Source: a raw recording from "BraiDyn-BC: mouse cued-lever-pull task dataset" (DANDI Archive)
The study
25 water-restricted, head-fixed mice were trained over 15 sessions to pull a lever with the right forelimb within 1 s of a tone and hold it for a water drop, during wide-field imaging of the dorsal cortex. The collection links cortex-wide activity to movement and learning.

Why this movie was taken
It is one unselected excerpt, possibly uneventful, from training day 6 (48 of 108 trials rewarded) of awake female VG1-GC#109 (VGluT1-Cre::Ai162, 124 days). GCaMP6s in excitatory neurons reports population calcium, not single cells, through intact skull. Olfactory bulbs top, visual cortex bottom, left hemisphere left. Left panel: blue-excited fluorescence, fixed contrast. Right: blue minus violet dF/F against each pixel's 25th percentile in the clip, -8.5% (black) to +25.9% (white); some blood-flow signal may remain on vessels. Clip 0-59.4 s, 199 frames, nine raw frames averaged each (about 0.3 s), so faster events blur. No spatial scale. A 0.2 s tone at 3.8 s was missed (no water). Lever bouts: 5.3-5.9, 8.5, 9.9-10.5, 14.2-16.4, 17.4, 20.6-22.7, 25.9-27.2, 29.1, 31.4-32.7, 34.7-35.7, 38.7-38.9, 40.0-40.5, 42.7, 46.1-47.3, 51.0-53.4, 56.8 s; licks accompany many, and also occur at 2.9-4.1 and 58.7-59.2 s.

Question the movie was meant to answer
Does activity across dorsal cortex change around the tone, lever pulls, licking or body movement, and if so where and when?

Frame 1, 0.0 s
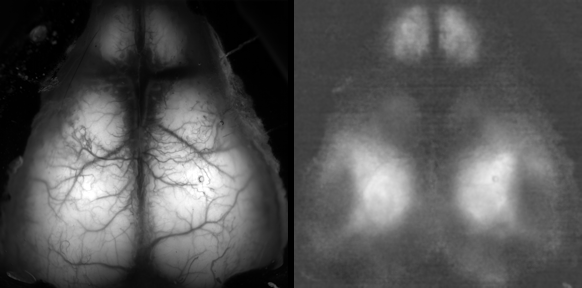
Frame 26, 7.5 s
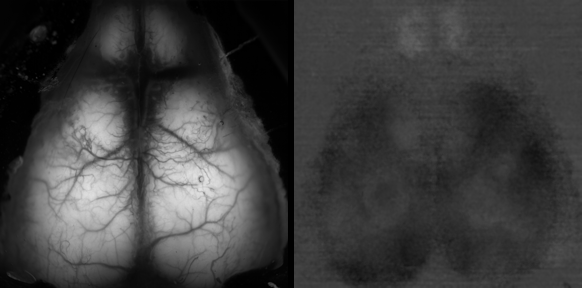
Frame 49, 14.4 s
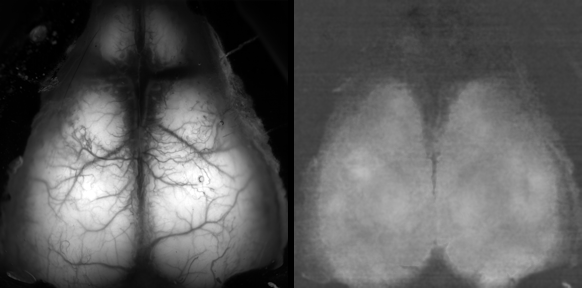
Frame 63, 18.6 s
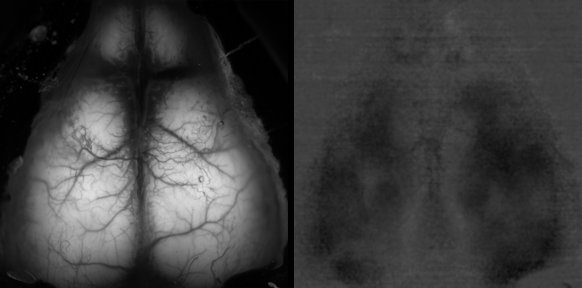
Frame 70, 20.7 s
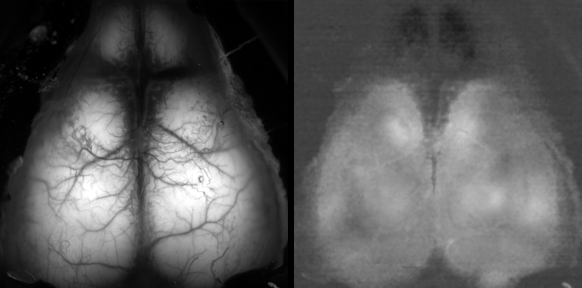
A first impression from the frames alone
A round subfield inside the parietal body map switches out of step with its rim. Seen: the parietal territory is not one unit. At 1.5 s the left patch is a faint ring around a dimmer centre, with a weaker ring on the right. A left ring recurs at 8.4 s, and at 9.9 s the left territory is strongly active around a dimmer disc. At 13.5 s the darkest point of left cortex lies within this patch. By 15.0 s the disc region is among the most active cortex on both sides, and at 52.5 s the right patch has a compact bright disc. The earlier notes treat these as single patches. Inference: one body-part representation, perhaps hindlimb, drops out early and is recruited after its neighbours, or is suppressed while neighbouring trunk or forelimb cortex is driven. Known: adjacent limb maps in mouse S1 are discrete and receive separate input. Residual haemodynamics or local optics could also create a ring, but a fixed optical defect would not change from dim to bright.

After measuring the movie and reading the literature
Faint round subfield within the parietal body map
In one mouse, a small round spot inside the left body-touch cortex was clearly dimmer than its surroundings in 2 of 12 bursts of activity and clearly brighter in 6, while otherwise following them almost exactly, as neighbouring body-part maps might.

What could not be tested comes first: no touch map, atlas overlay, limb tracking or unaveraged two-channel frames were available. Which body part this is, and what drives it, remain inference. All positive evidence comes from one mouse.

The parietal body territory lights up with nearly every movement bout. The picture first described is there: at 1.2-1.8 s and 8.4 s the left territory is a ring around a dimmer disc, with a weaker right match. It is shallow, 1-1.5% dF/F, in tissue that swings by more than 20%.

Three corrections follow. First, the disc is not generally out of step: disc and rim correlate at 0.996 left and 0.994 right, without lag, and the unexplained part is no larger than at many other sites. Late recruitment is unsupported, though delays under 0.3 s cannot be judged.

Second, several events were merged. The 9.9 s disc lies about 10 pixels behind the earlier ring and is left-sided. The 13.5 s dark spot is mostly violet subtraction.

Third, the faint ring is partly made by processing. In blue alone the left centre is dimmer than the rim, but the rim hardly stands above its surroundings, and the right ring disappears. The movie subtracts violet unscaled, whereas the authors fit a slope. Baseline offset and gain add to it.

What survives is narrow. The left posterior disc is clearly dimmer than its rim in 2 of 12 active episodes and clearly brighter in 6 of 12, in blue and corrected signals together. Its rise between 9.9 and 15.0 s is matched at 2 of 398 sites, for frames chosen afterwards. The right disc is never clearly dim in 11 active episodes. On day 13 a dim disc returns within 2 pixels, in 1 of 13 episodes. More broadly, front and back of the patch differ in a way shared by both hemispheres: r = 0.61, 0.30 and 0.84 on day 6, day 13 and at rest. Yet the finer left and right residuals do not agree (r = 0.13), and rest-session rings are few and scattered. Three other mice showed no recognised counterpart, unregistered.

Adjacent body-part maps driven unequally would give this. The nearest paper opened already treats hindlimb, forelimb and trunk as separate wide-field regions; limb cortex is known to engage around lever pulls. The source passages read analyse area averages and mention no such ring. I judge it a small case of known somatotopy, sharpened by correction; suppression is untested.

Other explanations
1. Haemodynamic/subtraction artefact makes the whole ring. FOR: in blue alone the rim hardly exceeds outside, the right ring vanishes, the 13.5 s spot is mostly violet. The movie subtracts violet unscaled; the authors fit a slope. AGAINST: the left dim centre persists for violet weights 0 to 1.5 and the posterior disc is as strong in blue. Blue itself contains blood signal, so this is not a complete exclusion. About 15% for everything; about 80% that it contributes at 1.5, 8.4 and 13.5 s.
2. Baseline offset or pure gain difference. FOR: left disc 25th percentile -0.65 against -0.02 for the rim; gain above 1 predicts dim-at-low, bright-at-high; the right disc is bright in 11 of 11 active episodes, as gain alone predicts. AGAINST on the left: after removing offset and gain, posterior residuals are -1.6, -2.1, -1.6% at f33-35 and +1.3, +1.3% at f51-52. About 10% on the left; sufficient for most of the right.
3. Late recruitment of the disc. FOR: dim at 9.9 s, bright at 15.0 s. AGAINST: different bouts; cross-correlation peaks at zero lag; front-to-back lags -0.006 to +0.024 s, below one 0.3 s frame. About 5%; short delays cannot be judged.
4. Active surround suppression. Untested: a population calcium signal cannot separate inhibition from less drive. About 5%.
5. Fixed skull or optical defect. Sign change argues against. About 2%.
(Rivals overlap, so figures do not sum to one.)

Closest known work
Nearest opened: PMC5328594 (by keyword), wide-field GCaMP treating HLS1, FLS1 and trunk as separate S1 regions, with limb stimulation to confirm sensory areas. Same: neighbouring limb fields as separable areas. Differs: no dim disc or ring, no lever task. Left as new: only a brief, 1-2% dim-disc state in one mouse during movement bouts.
PMC9671502 (by keyword): lever-pulling mice; somatosensory-limb cortex most informative before pulls. Differs: area-level components, no within-patch contrast, no haemodynamic correction.
PMC6814845 (by keyword): evoked limb responses, primary region and surround analysed separately, after nerve ligation. Differs: evoked, no dim disc.
PMC7179949 (LocaNMF), PMC10097678 (forelimb proprioception), PMC12119086 (haemodynamic occlusion): search results only, not opened.
PMC12307678: source, opened by keyword.

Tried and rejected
Strict eight-sector ring detector: 3 hits in the main movie, all at the reported left site (f5, and two in f25), none in five other movies. Looser detector: responds at many sites in all movies, with stronger scores elsewhere, up to 2.9%, so ring shape alone is not special. Seed map of the left residual did not pick out the right disc (correlation 0.001; right seed to left 0.11), against a coupled bilateral subfield. Rim derivative or outside trace did not remove the residual. Lag hypothesis not supported. Saturation: 2-3% of left-panel values in the patches, excluded; it blocked the rest-session blue test. Nine-frame averaging and the choice of excerpt cannot be checked here: averaging hides fast order, and one 60 s clip gives few episodes.

